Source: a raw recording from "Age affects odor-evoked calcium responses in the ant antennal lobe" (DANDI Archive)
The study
The authors image calcium in the antennal lobe of living clonal raider ants (Ooceraea biroi) to ask whether odour coding differs between young, nurse-like adults (about two weeks old) and older, forager-like adults (about two months old). Ants receive five general odorants, two alarm pheromones or paraffin oil solvent.

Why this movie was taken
It is one recording of many in that collection, not chosen for what it shows. A 20-day-old line B worker was given 48% ethylpyrazine, a general odorant, triggered from 2.4 to 7.4 s. GCaMP6s in Orco-positive olfactory sensory neurons reports calcium in their axons in the glomeruli. Two-photon imaging of the right lobe; up is lateral, right is anterior. Top row: mean of 4 planes 25-70 µm deep; bottom row: mean of 4 planes 85-130 µm deep. Left: fluorescence; right: dF/F against the first 3 volumes (dark grey no change, brighter a rise, black a fall). 40 volumes, 1.21 s apart, 0 to 47.18 s; pixels 0.385 µm. Only 8 of 33 planes are used, so some glomeruli are missed. Planes are aligned in x and y only; depth shifts can cause flicker or mottling, and bleaching slow dimming.

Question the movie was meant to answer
Does calcium in the glomeruli change around the odour stimulus, and if so where, when and for how long?

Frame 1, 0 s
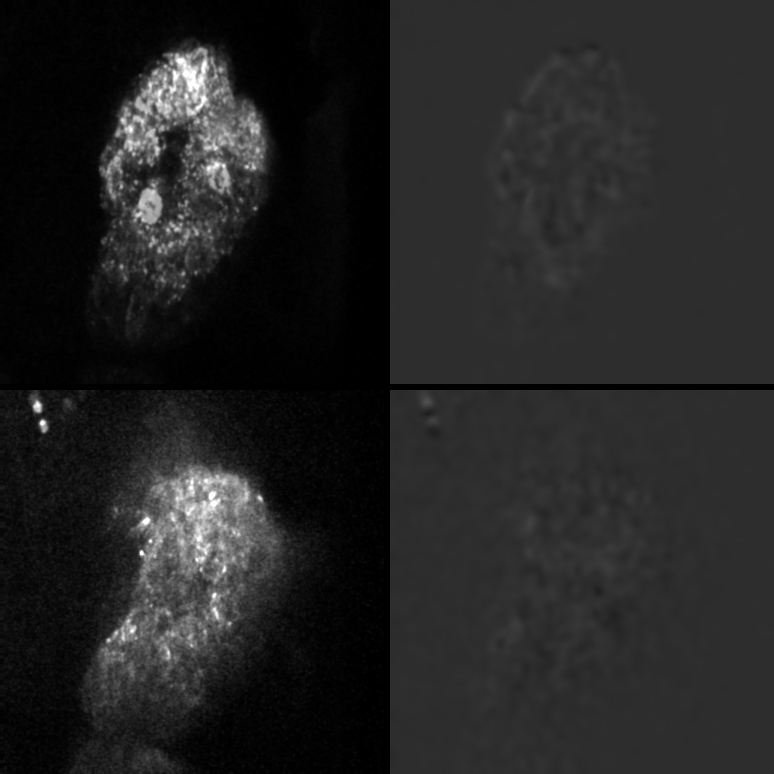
The ant's antennal lobe, the first relay for smell, is at rest here, before any odour arrives. Olfactory sensory neurons in the antenna carry odorant receptors paired with the co-receptor Orco, together forming odour-gated cation channels. From work in insects generally, neurons with the same receptor send their axons to the same glomerulus, where they contact projection and local neurons; clonal raider ants have roughly 500 glomeruli. Spikes reaching the axon terminals open calcium channels, so GCaMP6s reports sensory input to each glomerulus rather than the lobe's output.

The axon terminals already show resting fluorescence, strongest in the lateral part of the shallow planes and in two compact, probably single, glomeruli farther medially. This unevenness could reflect axon density, GCaMP6s level or resting calcium, so a bright glomerulus is not necessarily an active one. The dark core between them probably holds little Orco-positive axon. Deeper terminals look dimmer and more blurred, as expected with scattering.

Calcium shows no glomerulus-shaped rise: dF/F is nearly flat with faint mottling, although this volume is part of its own baseline. Ethylpyrazine will test which receptor-defined axon groups it recruits, and whether their calcium outlasts the pulse.

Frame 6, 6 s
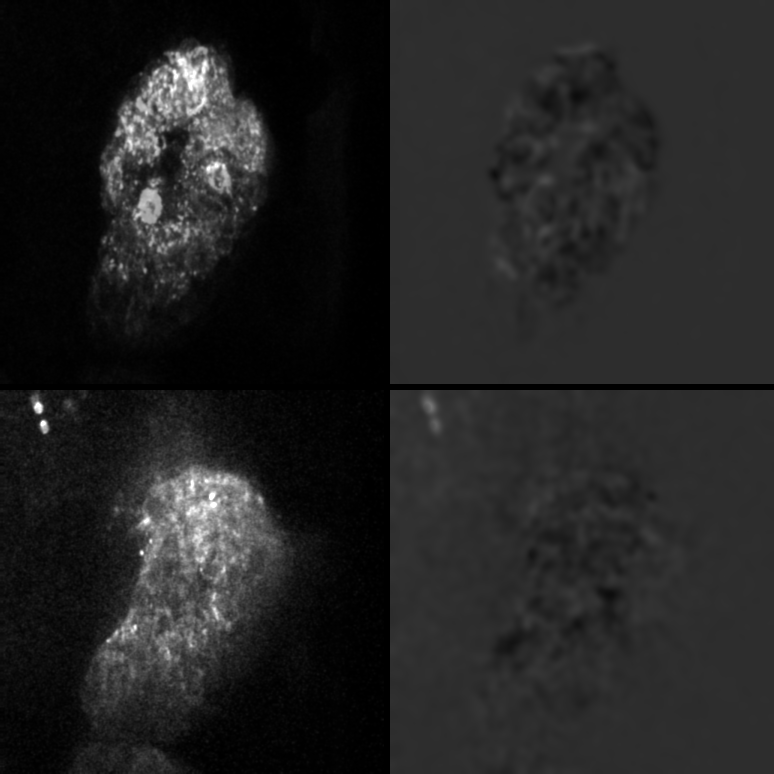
Most of the Orco-positive axons show no clear calcium response, although ethylpyrazine delivery was triggered about 3.6 s ago. One small patch at the posterior edge of the shallow lobe, in its medial half, brightens slightly by 4 s and remains so through 6 s. It could be a weakly recruited glomerulus, its terminals admitting calcium as odour-driven spikes arrive. However, the patch is faint and runs along the edge, where tissue movement could also produce it, so I would treat it as a candidate only.

Elsewhere, dF/F drifts below baseline as dark mottling at both depths, and the two bright medial glomeruli show no distinct rise. Such broad, patchy dimming that ignores glomerular borders probably reflects bleaching and a small depth shift rather than inhibition of the axons. That drift could hide weak responses. The rising pair of spots in the deep planes lies outside the lobe, so it is not evidence of glomerular input.

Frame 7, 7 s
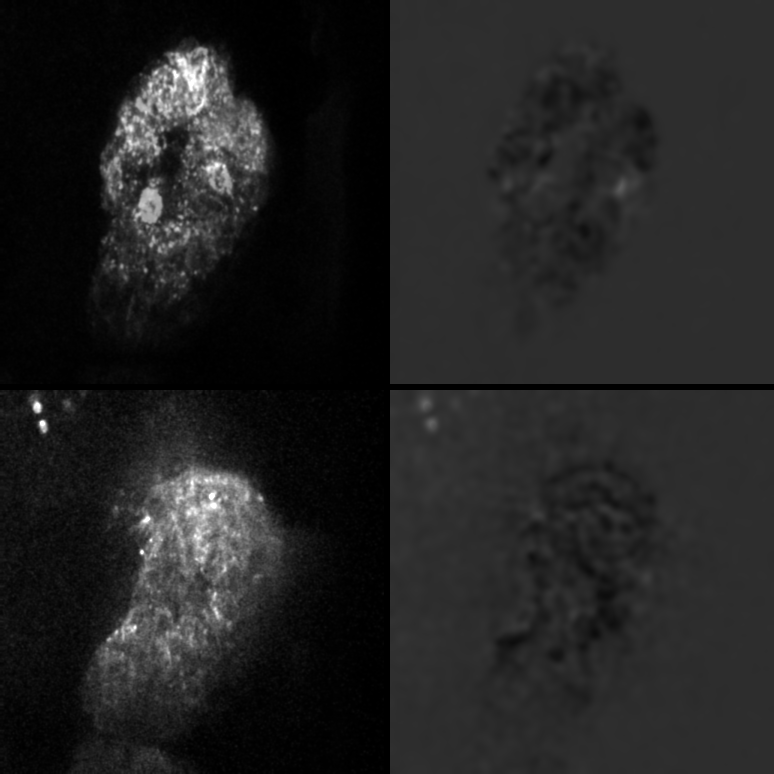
One small group of Orco-positive axons is now taking up calcium: a compact rise appears in the shallow lobe at the anteromedial border of the more anterior bright medial glomerulus. Fluorescence there is about 17% above its starting level while the lobe as a whole has dimmed by about 5%. The terminals immediately around it look as they did before the odour, so a tissue shift is an unlikely cause. Ethylpyrazine is probably driving neurons of one or a few receptor types, whose spikes open calcium channels in the terminals. In a second ethylpyrazine trial of this ant, and in two other ants, a similar place brightens from about 7-8 s; in this ant's solvent trial it does not. That makes odour the best explanation.

The delay of nearly 5 s after the trigger is probably mostly odour travel to the antenna, plus GCaMP6s's rise.

The posterior-edge patch I called a candidate has faded with the odour still on, so it was probably movement. In the deep lobe, dark curved bands now follow the tissue contours, again suggesting displacement rather than inhibited axons. No widespread recruitment is visible.

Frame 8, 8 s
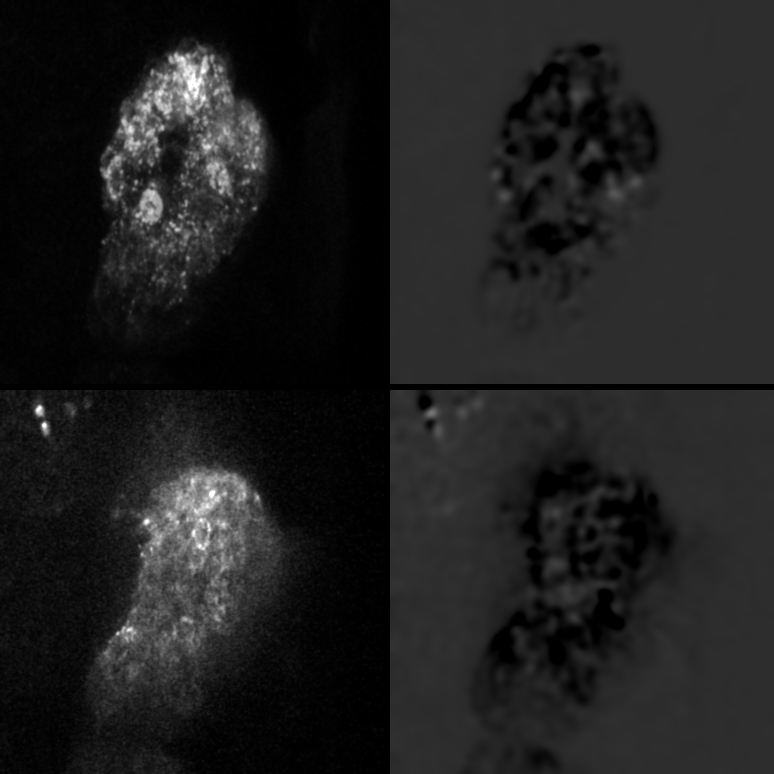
The ant's brain has probably shifted in depth, so this volume samples partly different axon terminals and says less about their calcium. In the deep planes a ring-shaped outline, probably the rim of one glomerulus, appears where none was visible at 7 s. In the shallow lobe, the more posterior bright glomerulus looks smaller and the terminals around it have changed texture. Cells outside the lobe, or other bright bodies there, are also displaced, leaving paired dark and bright marks. Head muscle contraction or foregut movement could produce this. Its timing near odour offset at 7.4 s is probably coincidence, because no comparable shift comes at this time in a second ethylpyrazine trial of this ant or in two other ants.

dF/F falls abruptly in dark patches at both depths. Inhibition of nearly all Orco-positive axons in one volume is unlikely, and the patches do not follow glomeruli.

The response beside the anterior bright glomerulus persists as diffuse spots: its fluorescence stays about 15% above the start while the shallow lobe drops to about 14% below. It therefore holds against the general loss, although the shift makes its size uncertain, and similar faint spots now appear at the posterior edge.

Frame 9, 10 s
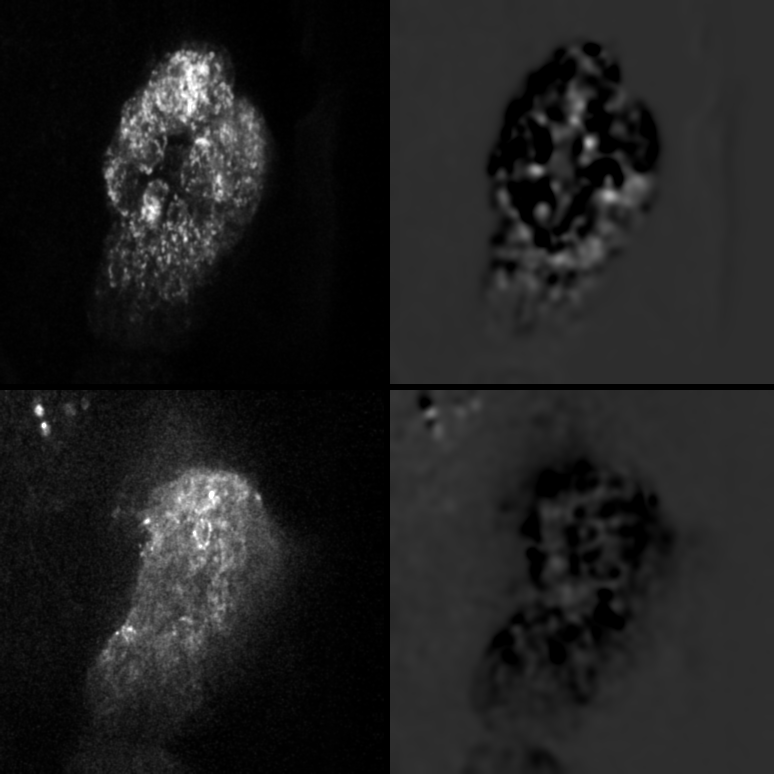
The ant's brain appears to have settled at a new depth, so the shallow planes now cut through different axon terminals. The deep terminals look almost the same as at 8 s, including the ring-shaped glomerulus, while the shallow lobe has changed sharply: its dark core is wider, curved outlines surround dim interiors, and both bright medial glomeruli have changed shape. One displacement during the 8 s volume, reaching the deep planes before the shallow ones were fully affected, could explain this order if planes are scanned in sequence.

The outlines suggest that Orco-positive axons end mainly in the outer shells of some glomeruli, as in honeybees.

Most new dF/F spots coincide with these newly sampled rims and terminals, beside deep losses, so they are poor evidence of calcium entry. The response near the anterior bright glomerulus is different in origin, because it began at 7 s while the shallow terminals were still in place. It now reads nearly 50% above its start, but that jump is inflated by the new plane, and it joins a broad medial brightening that may be displacement. The odour response therefore continues past offset, at a strength this volume cannot give.

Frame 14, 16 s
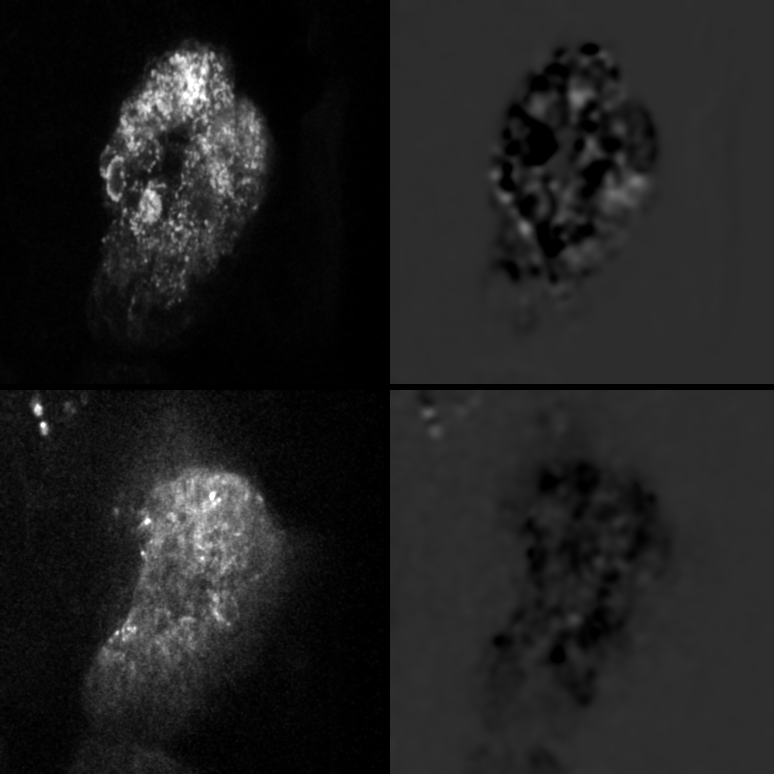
The ant's brain is probably moving back toward its earlier depth, carrying different axon terminals through the imaged planes. The shallow and deep views barely change until 12 s, then shift by 13 s, partly reverse at 15 s, and shift again by 16 s. The ring-shaped glomerulus has left the deep planes, while a closed oval rim now shows at the posterior edge of the shallow lobe, and the posterior bright medial glomerulus looks more compact and evenly filled. The settling I described at 10 s was therefore only a pause.

The dF/F losses ease at both depths, while most shallow rises weaken with them, as expected if both came from displacement. The broad medial brightening posterior to the response has gone by 16 s, so it too was probably displacement.

The anteromedial response behaves differently. It stays about 50% above its start from 10 to 15 s without following the back-and-forth shift, and is still about 40% above at 16 s, some 8 s after odour offset. Its axons therefore probably still hold raised calcium, either because ethylpyrazine lingers at the antenna or because the neurons keep firing.

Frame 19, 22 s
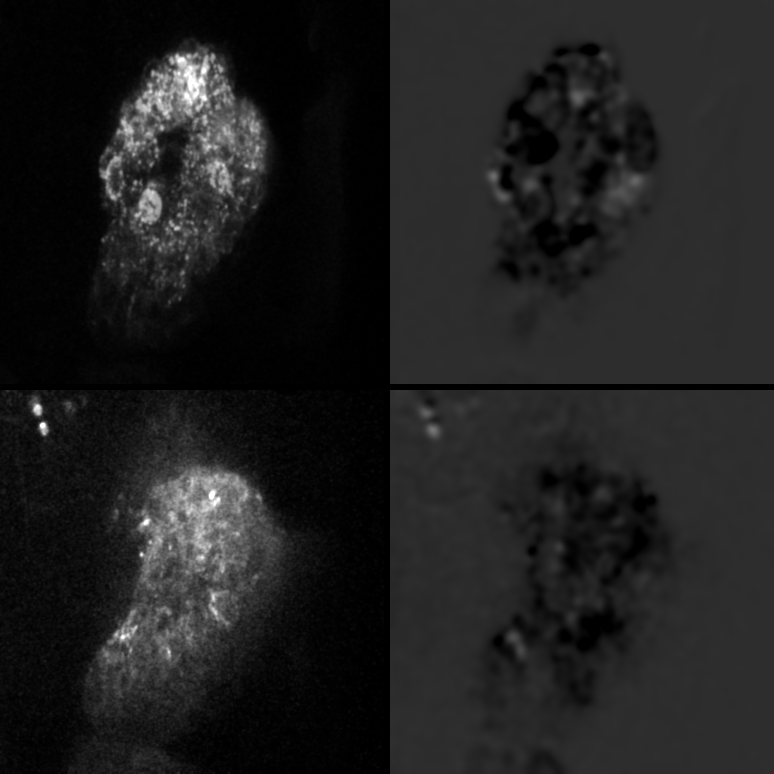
Calcium remains raised in the anteromedial group of axons about 15 s after the odour ended, while the rest of the antennal lobe comes nearly to rest. From 17 s the shallow planes hold nearly the same axon terminals, close to those before the odour. The anterior bright medial glomerulus shows a rim around a dimmer centre, and the posterior one stays compact. The dF/F losses weaken until 18 s and then deepen again to 22 s. This back-and-forth suggests small remaining tissue movements, while the persistent losses suggest bleaching and some terminals that have not returned to their plane.

The anteromedial rise stays in place and declines smoothly, from about 40% above its start at 17-18 s to about 30% at 22 s, while the losses around it ease and return. It covers roughly 90 square micrometres, about 11 micrometres across, as expected for one or a few glomeruli. A response this long is unusual for a 5 s pulse, but in fly sensory axons some glomeruli also stay active after a 10 s odour ends (PMC5960692). Lingering odour or continued firing could sustain it here. At 22 s, a dark-and-bright pair at the deep lobe's posterior edge looks like displacement.

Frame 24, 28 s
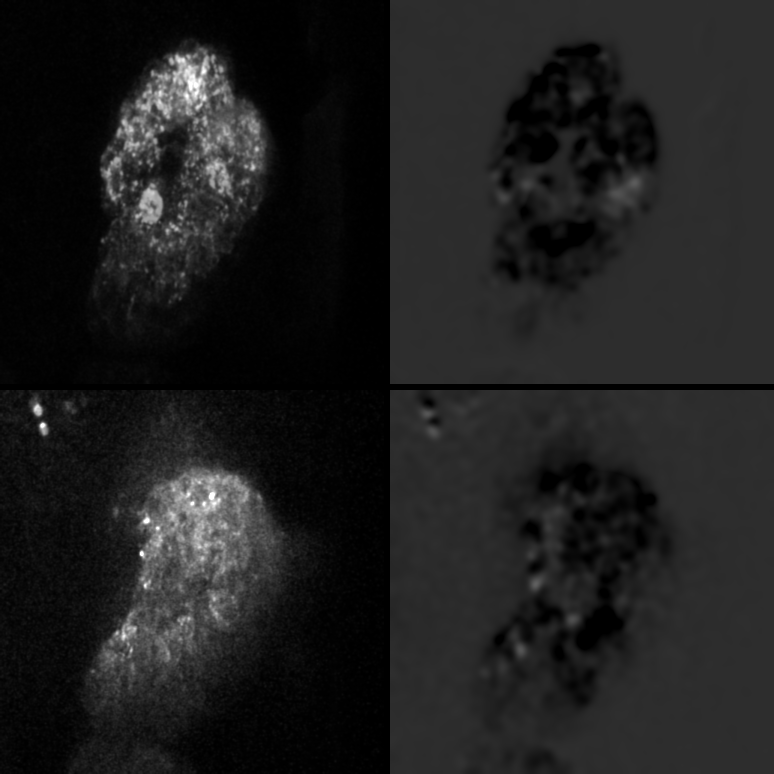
The anteromedial axons still hold raised calcium about 20 s after odour offset, and no further group has joined them; the axon terminals are still moving slightly through the imaged planes. The shallow dF/F losses ease at 24 s, return at 25 s, ease again at 27 s and deepen at 28 s. Bleaching cannot reverse like this, and many receptor types switching together without an odour is unlikely. Small pulses of the brain, perhaps from muscle, gut or haemolymph movement, are a better guess, though the 1.21 s sampling cannot reveal their true rhythm.

A slightly larger shift probably occurs at 28 s: the oval rim at the shallow posterior edge becomes indistinct, the posterior bright medial glomerulus looks more filled, and different bright puncta come into view in the deep lobe.

The anteromedial response changes little through these pulses, going from about 30% to 26% above its start while the whole shallow lobe also dims. Its steadiness against movement that clearly affects its neighbours favours sustained activity, with only a small contribution from displacement.

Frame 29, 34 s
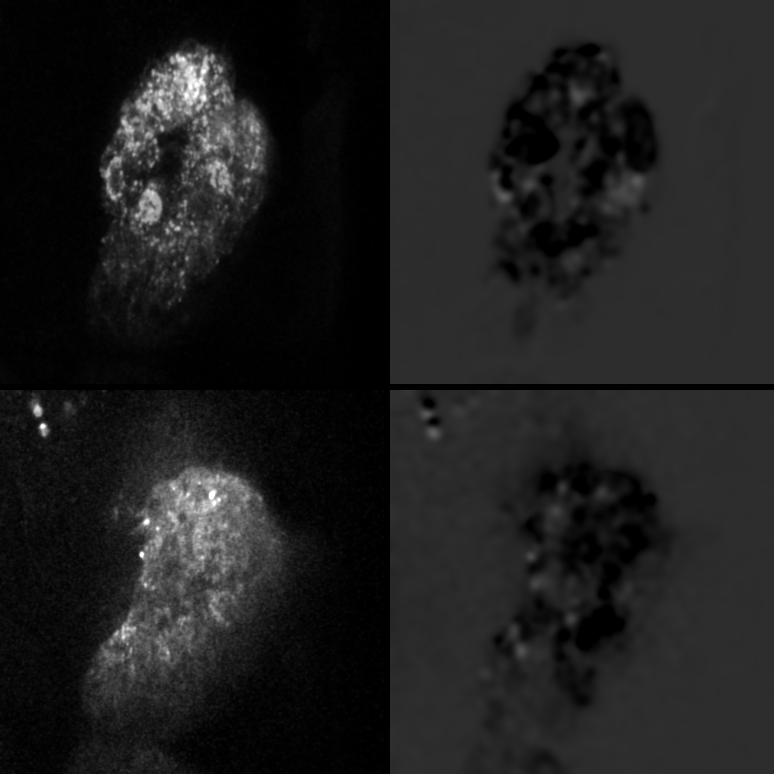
The antennal lobe shows no second odour-evoked response about 27 s after offset, while the anteromedial response continues and the axon terminals still shift slightly through the imaged planes. The oval rim at the shallow posterior edge is distinct again by 29 s, so the larger shift I inferred at 28 s was brief.

The posterior bright medial glomerulus shows how movement looks. Its dF/F is faintly raised at 29-30 s, outlined by a thin dark arc at 31-33 s, and dark in part by 34 s. A loss that traces its border suggests that its edge moved, whereas less calcium in its terminals should dim it more evenly. The shallow medial losses again ease and return, while the loss beside the dark core stays deep throughout, probably because those terminals remain out of plane.

The anteromedial rise does not trace a border in this way. It fills the same compact area, still about 23% above its start while the lobe as a whole is nearly 20% below, which fits raised calcium better than a moved edge. The deep lobe changes only in small flickers.

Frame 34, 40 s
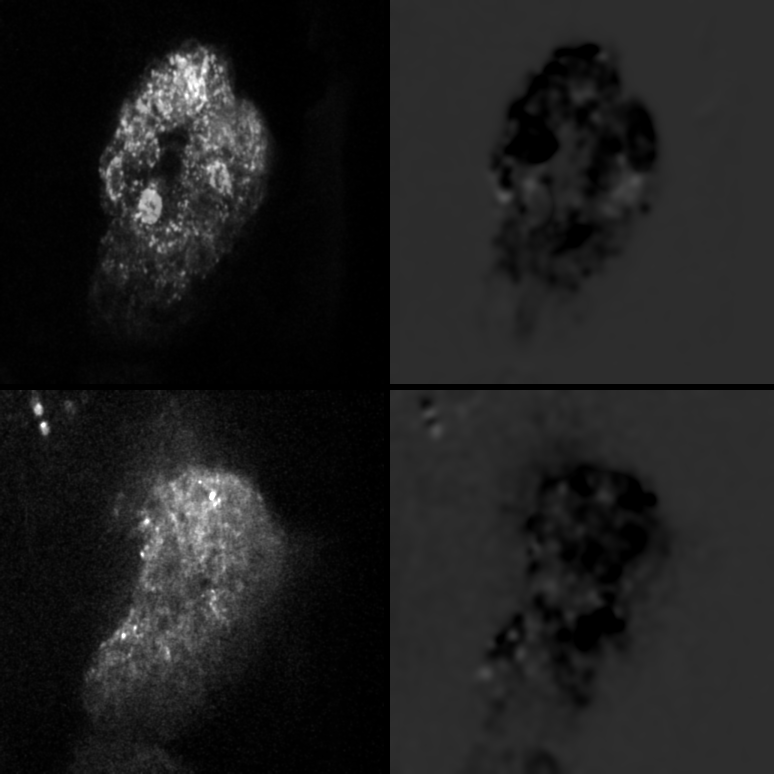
Calcium in the anteromedial axons is slowly subsiding but has not returned to rest about 32 s after offset, and no other axons have been newly recruited. Fluorescence there falls from about 23% to 15% above its start over these 6 s while the lobe as a whole hardly dims, so some of the fall is probably real decay rather than bleaching. The rim of the adjacent bright glomerulus is clearer at 40 s.

The remaining changes look like slow drift of the axon terminals. The posterior bright medial glomerulus loses the partial dF/F loss it had at 34 s and is near baseline or faintly raised by 40 s, while the shallow medial losses shrink. This reversal, with no odour present, supports my reading that its edge had moved rather than that its axons were inhibited.

The deep terminals go the other way: the small rises among them fade, and their losses merge into a more even darkening by 38-40 s. Slow bleaching probably contributes, since the deep lobe dims even more in this ant's solvent trial, but the puncta and dark-bright pairs changing along the posterior edge indicate a shift too.

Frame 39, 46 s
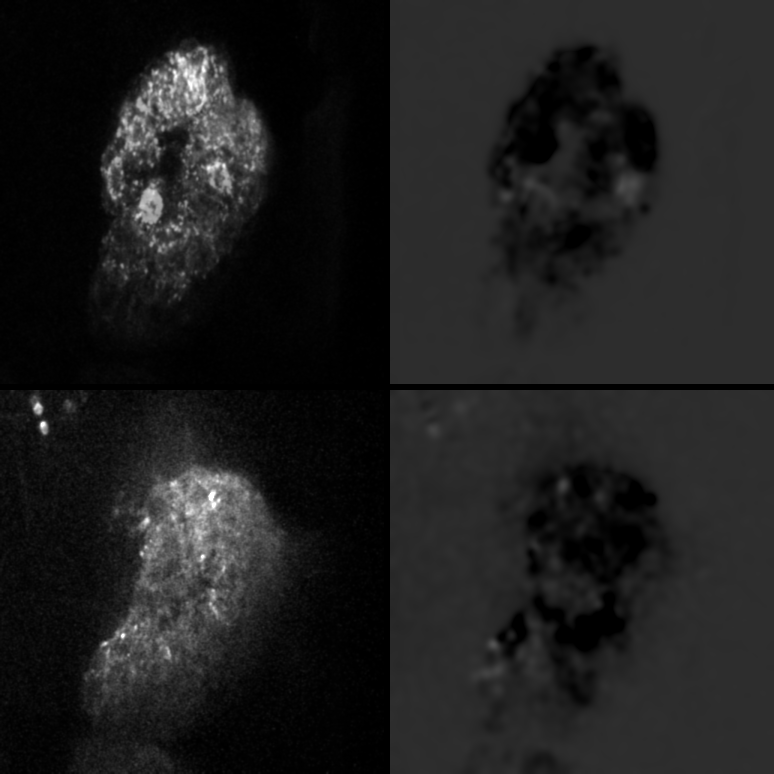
The antennal lobe ends this interval close to its starting position, with the anteromedial axons still brighter than before the odour and no other glomerulus showing new calcium entry almost 40 s after offset. The same shallow terminals remain in view, including the oval posterior rim and both bright medial glomeruli, while the shallow losses deepen at 45 s and ease at 46 s, as with the earlier small movements.

In the deep lobe, the losses toward its medial half stay strong and look more joined, whereas a small lateral rise, faint at 40 s, is clearer from 41 s. The fading of deep rises I described at 40 s was therefore not uniform, so bleaching alone cannot explain it.

The anteromedial rise is now only about 16% above its start, but stands out because the lobe around it has dimmed by about 19%. At 46 s the shallow terminals match those before the odour about as well as at any time since the shift, and the rise is still compact, which argues against displaced terminals as its main cause. This is the one convincing ethylpyrazine response in these planes; movement near odour offset could have hidden others, and unsampled glomeruli may have responded.

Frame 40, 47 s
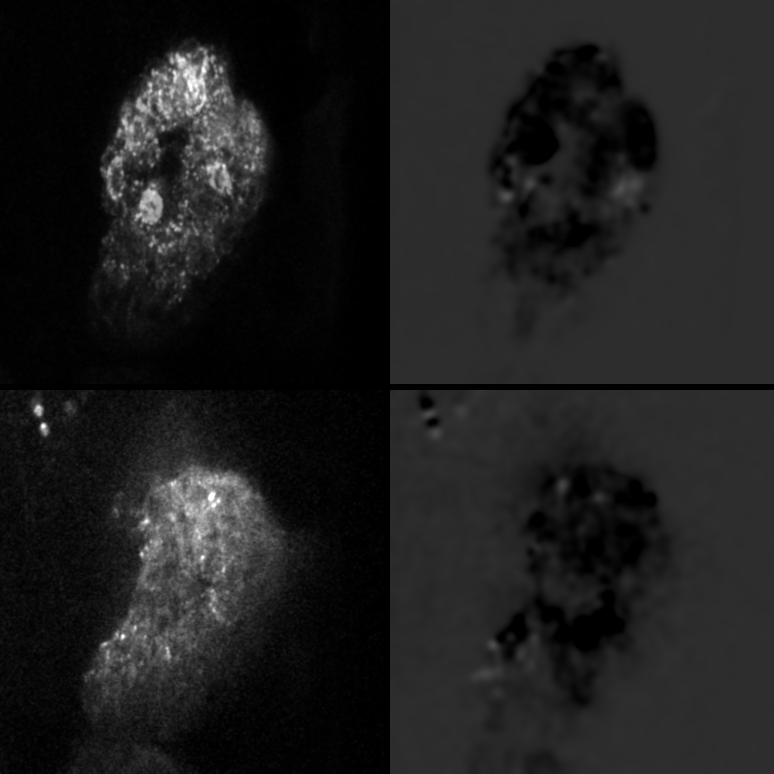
The ant's antennal lobe ends the recording without a second odour-evoked response, about 40 s after offset, and its axon terminals make one more small shift. The bright bodies outside the deep lobe move slightly relative to it, leaving dark-and-bright pairs that were nearly absent at 46 s. In the same volume the shallow losses spread a little around the posterior bright medial glomerulus, which loses its faint rise, while small spots near the oval posterior rim sharpen. Movement outside and inside the lobe together supports displacement over a change in sensory input for these changes.

The anteromedial response passes through this shift almost unchanged, still about 18% above its start, which again separates it from the movement. Its axons probably still carry more calcium than before the odour, although a part of this residue could be a terminal or two held slightly out of plane. The deep losses barely change. In this one trial, ethylpyrazine therefore recruits one small, late and long-lasting group of sensory axons in the sampled planes, and the recording ends before that group returns to rest.

